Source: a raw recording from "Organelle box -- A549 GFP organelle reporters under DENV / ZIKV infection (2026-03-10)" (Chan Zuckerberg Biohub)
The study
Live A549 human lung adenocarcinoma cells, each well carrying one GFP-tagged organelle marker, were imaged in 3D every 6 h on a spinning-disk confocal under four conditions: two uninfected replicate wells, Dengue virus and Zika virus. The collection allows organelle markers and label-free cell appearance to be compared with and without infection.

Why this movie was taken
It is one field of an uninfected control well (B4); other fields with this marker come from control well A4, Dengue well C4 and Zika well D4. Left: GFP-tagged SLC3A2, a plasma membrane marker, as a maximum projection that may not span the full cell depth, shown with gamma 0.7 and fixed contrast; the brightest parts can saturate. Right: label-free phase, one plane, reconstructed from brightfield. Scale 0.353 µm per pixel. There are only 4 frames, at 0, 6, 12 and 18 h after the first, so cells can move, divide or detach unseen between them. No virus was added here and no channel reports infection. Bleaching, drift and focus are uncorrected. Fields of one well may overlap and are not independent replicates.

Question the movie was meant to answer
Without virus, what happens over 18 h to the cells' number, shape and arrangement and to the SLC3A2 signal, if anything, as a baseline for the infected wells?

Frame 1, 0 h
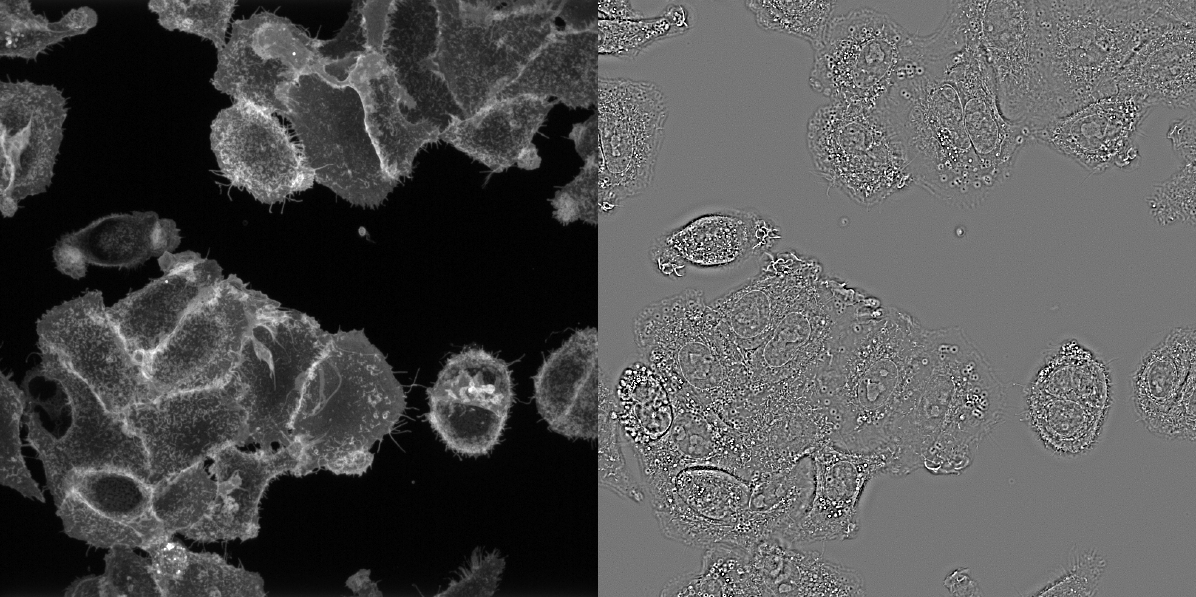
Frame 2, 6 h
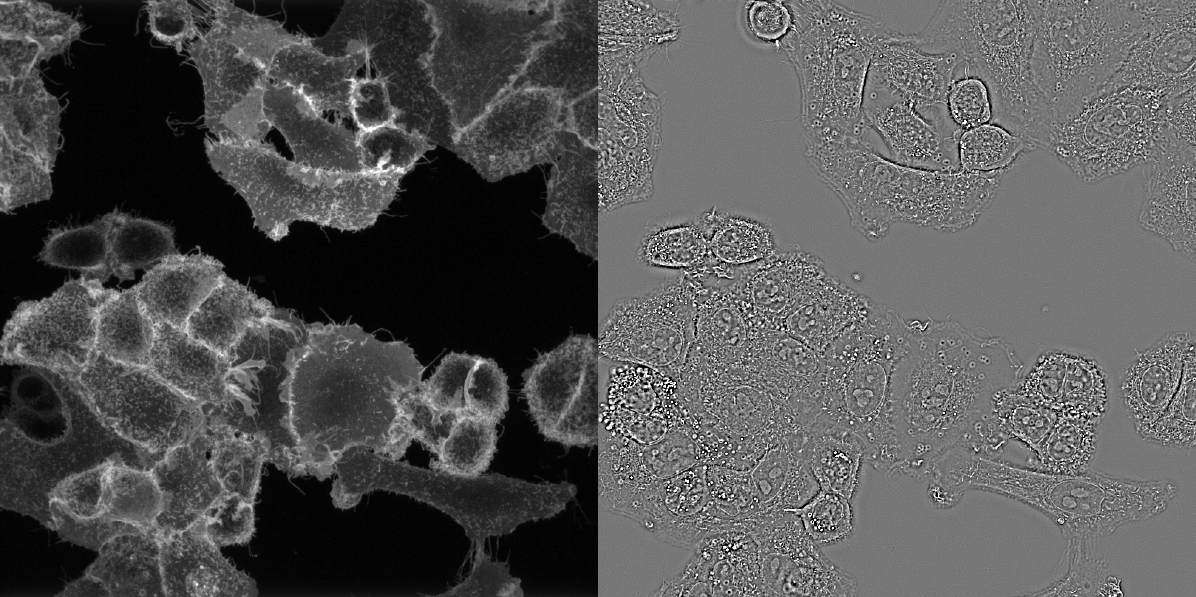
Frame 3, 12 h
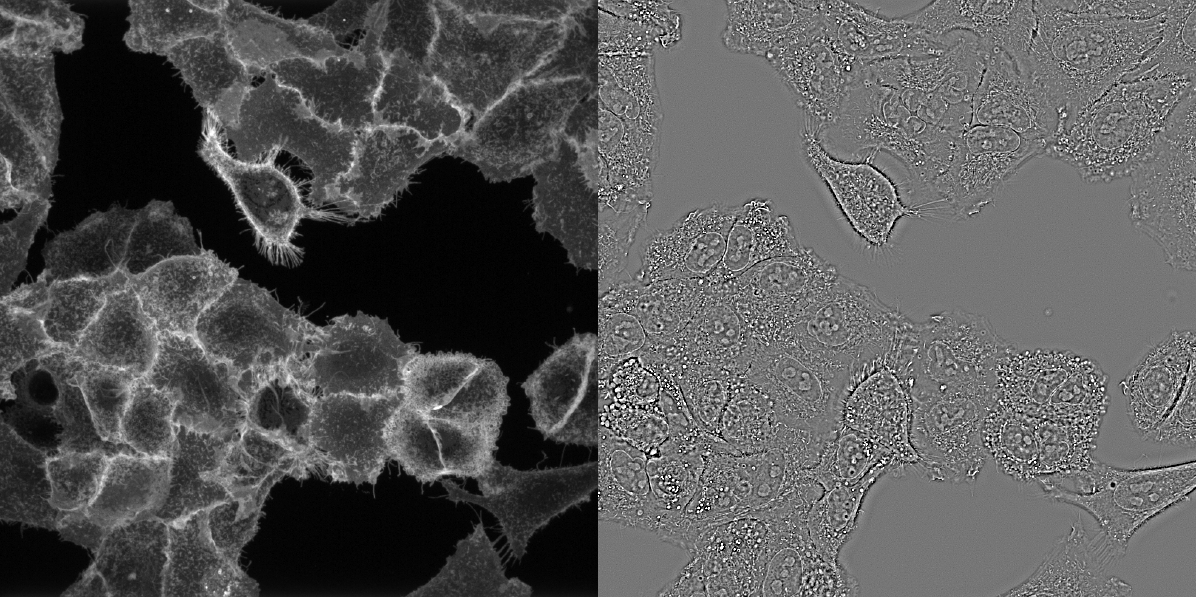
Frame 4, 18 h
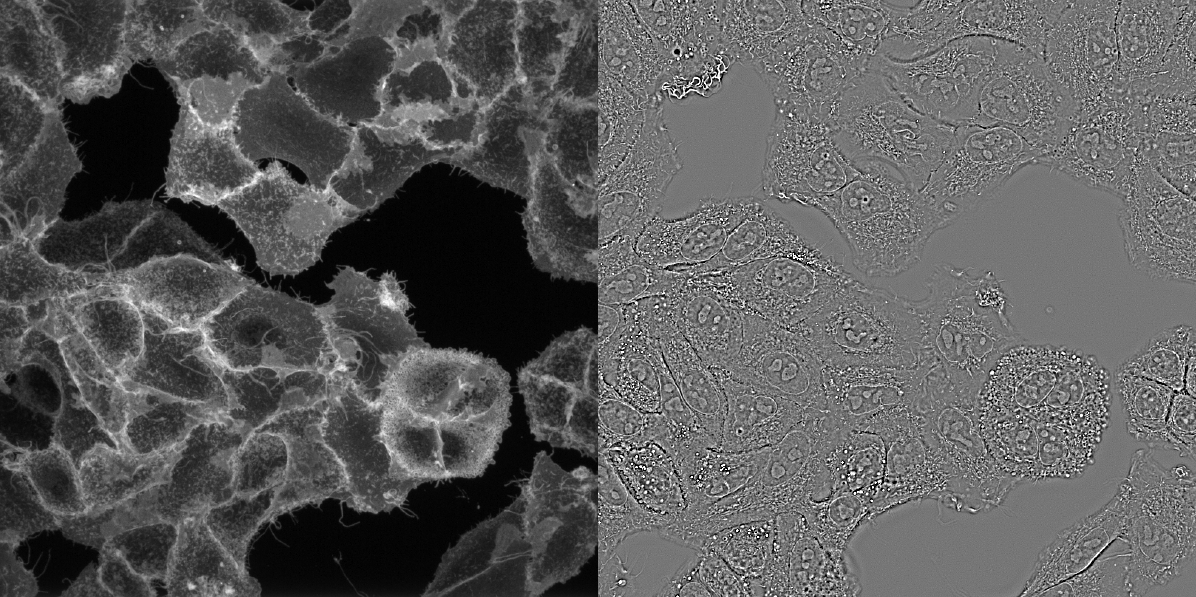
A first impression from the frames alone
A low-SLC3A2 state appears to pass from one cell to both daughters and survives compaction, division and re-spreading. Seen: the spindle cell at 0 h, the apposed pair at 6 h and the flattened pair at 12 and 18 h all stay near 0.3 of their neighbours' SLC3A2 level, and both members of the pair are similarly dim. Known: turnover and resynthesis of a surface protein would normally erase short-lived fluctuations, whereas clonal or epigenetic differences last. Inference: this is a heritable expression state (reporter silencing, unequal tag copy number or truly low CD98hc) rather than a passing shape or cell-cycle effect, because it holds through very different cell heights. If total CD98hc is low, the cells may differ in amino-acid uptake and integrin signalling, yet they still apparently divide and integrate. The parent-daughter link crosses a 6 h gap.

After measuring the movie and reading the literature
Dim membrane-protein cell gives two equally dim daughters
A cell carrying little of a glowing membrane protein is replaced by two similarly dim cells, at roughly 40% of their neighbours' brightness for at least 12 hours, which simply sharing out a long-lived protein could explain, although neither the division nor its cause was observed directly.

What could not be tested comes first: the division fell in an unfilmed 6 h gap, and total CD98hc, a membrane dye, z-stacks, genotype and later generations are unavailable. Cause and mechanism are therefore untested, and the case itself is one lineage.

Seen in that lineage: a dim spindle-shaped cell above the lower island at 0 h, two touching nucleated cells at the same place at 6 h, then a flattened pair with adjacent nuclei. Division is the natural inference. With gamma removed, the cell is 0.52 of its outlined neighbours, and the two members are 0.37/0.40, 0.40/0.46 and 0.40/0.50 at 6, 12 and 18 h. Thus 'near 0.3 throughout' is not right, although flat interiors reach 0.32-0.40. At 0 h another island cell is 0.58 and one folded end lobe is as bright as neighbours. The members drift from 1.09-fold to 1.25-fold apart.

Could the projection have made this? In part. Tall centres read 0.15-0.25, and shrinking the 6 h outlines drops them to 0.12-0.16, as expected if the cell tops are missed. The flat pair remains dim with every outline shrunk (0.32-0.50), so this is unlikely to be the whole cause. Projected totals (562, then 389-479) are only roughly conserved.

Is it special? Relative level persisted in 9 of 9 hand-picked lineages with 0 and 18 h values, from four movies. Seven probable sister pairs differ by a median 1.19-fold, same-field non-sisters by 1.76-fold. Without tracking, local brightness 6 h apart correlates in 6 of 6 movies (0.57-0.81), partly because cells stay put. Against a fixed state: 3 of 7 sister pairs differ 1.48-1.69-fold, the three brightest lineages fell to 0.63-0.76 of their start, the log slope from 0 to 18 h is 0.73, and the untracked 0-18 h correlation in this movie is only 0.16. Most lineages were visible extremes, which inflates the correlations. No other dim parent with two separately measured dim sisters was counted.

The first reader inferred a heritable state because turnover should erase short-lived differences. That does not follow from 18 h and one division. Overexpressed CD98 in HEK293 remains above 50% after 6 h without synthesis, and stable reporters keep lineage levels for 3-4 cycles whereas unstable ones do not (PMC4274012, the nearest paper). Early sister similarity is attributed to partition. Unequal tag copy number, silencing or truly low CD98hc may set the level; effects on uptake or integrins are speculation.

The record is silent on this and no paper was found. What is left as new is one SLC3A2-GFP example of known expression memory. Its use is a caution: in the lineages traced, brightness differences persist without virus, so single dim cells in infected wells mean little.

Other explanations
1. Stable expression difference (unequal tag copy number, silencing in a non-clonal pool, or truly low CD98hc) as the source of the low level: about 45%, compatible with carry-over. For: no recovery in 18 h; bright and dim lineages coexist. Against: no test available; levels drift (slope 0.73) and the two members separate to 1.25-fold. The record does not say whether the line is clonal.
2. Shape or focus artefact as the whole cause: about 12%. For: centres of the tall cells are only 0.15-0.25, shrinking the outline at 6 h lowers the value to 0.12-0.16, end lobe at 0 h is 1.16, and a large flat cell elsewhere is 0.45-0.50. Against: when flat at 12-18 h, every outline shrink still gives 0.32-0.50.
3. The pair came from elsewhere: about 5%. For: 6 h unfilmed. Against: one cell replaced by two at the same place, both dim.
4. Bleaching, saturation or display scaling: under 3%.

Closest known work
Nearest: PMC4274012 (opened, passages). Same: filmed every 10 min over 3-4 cycles, high cells gave high lineages and low cells low daughters when reporter mRNA and protein were stable; lost with short-lived reporters; gradual silencing was rare (1-2%). Differs: transgenic reporters and dense tracking, not SLC3A2 in A549. Left as new: only the example, one SLC3A2-GFP lineage.
PMC6418128 (opened, passages): sister and mother-daughter correlation in mouse embryonic stem cells; early sister similarity explained by partition of protein and mRNA. Differs: short-lived transcriptional reporters.
PMC9418156 (opened, passages): overexpressed wild-type CD98 stays above 50% after 6 h of cycloheximide in HEK293. Differs: bulk, no lineages, longest time 6 h.
PMC10980719 and PMC9942930 (not opened, search results): expression memory in general.
Nothing found on inheritance of CD98hc level in A549.

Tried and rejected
Bleaching, saturation and background drift. A constant 0.3 ratio (whole cells 0.37-0.52). Height as the only cause (flat pair 0.32-0.50). My first draft's non-sister figure, 1.81-fold, pooled fields; the same-field figure is 1.76. The lineage set is hand-picked and not blinded. A4 field 3 and DENV field 4 were viewed and tested only without tracking. The last literature search was refused, as the quota was used.

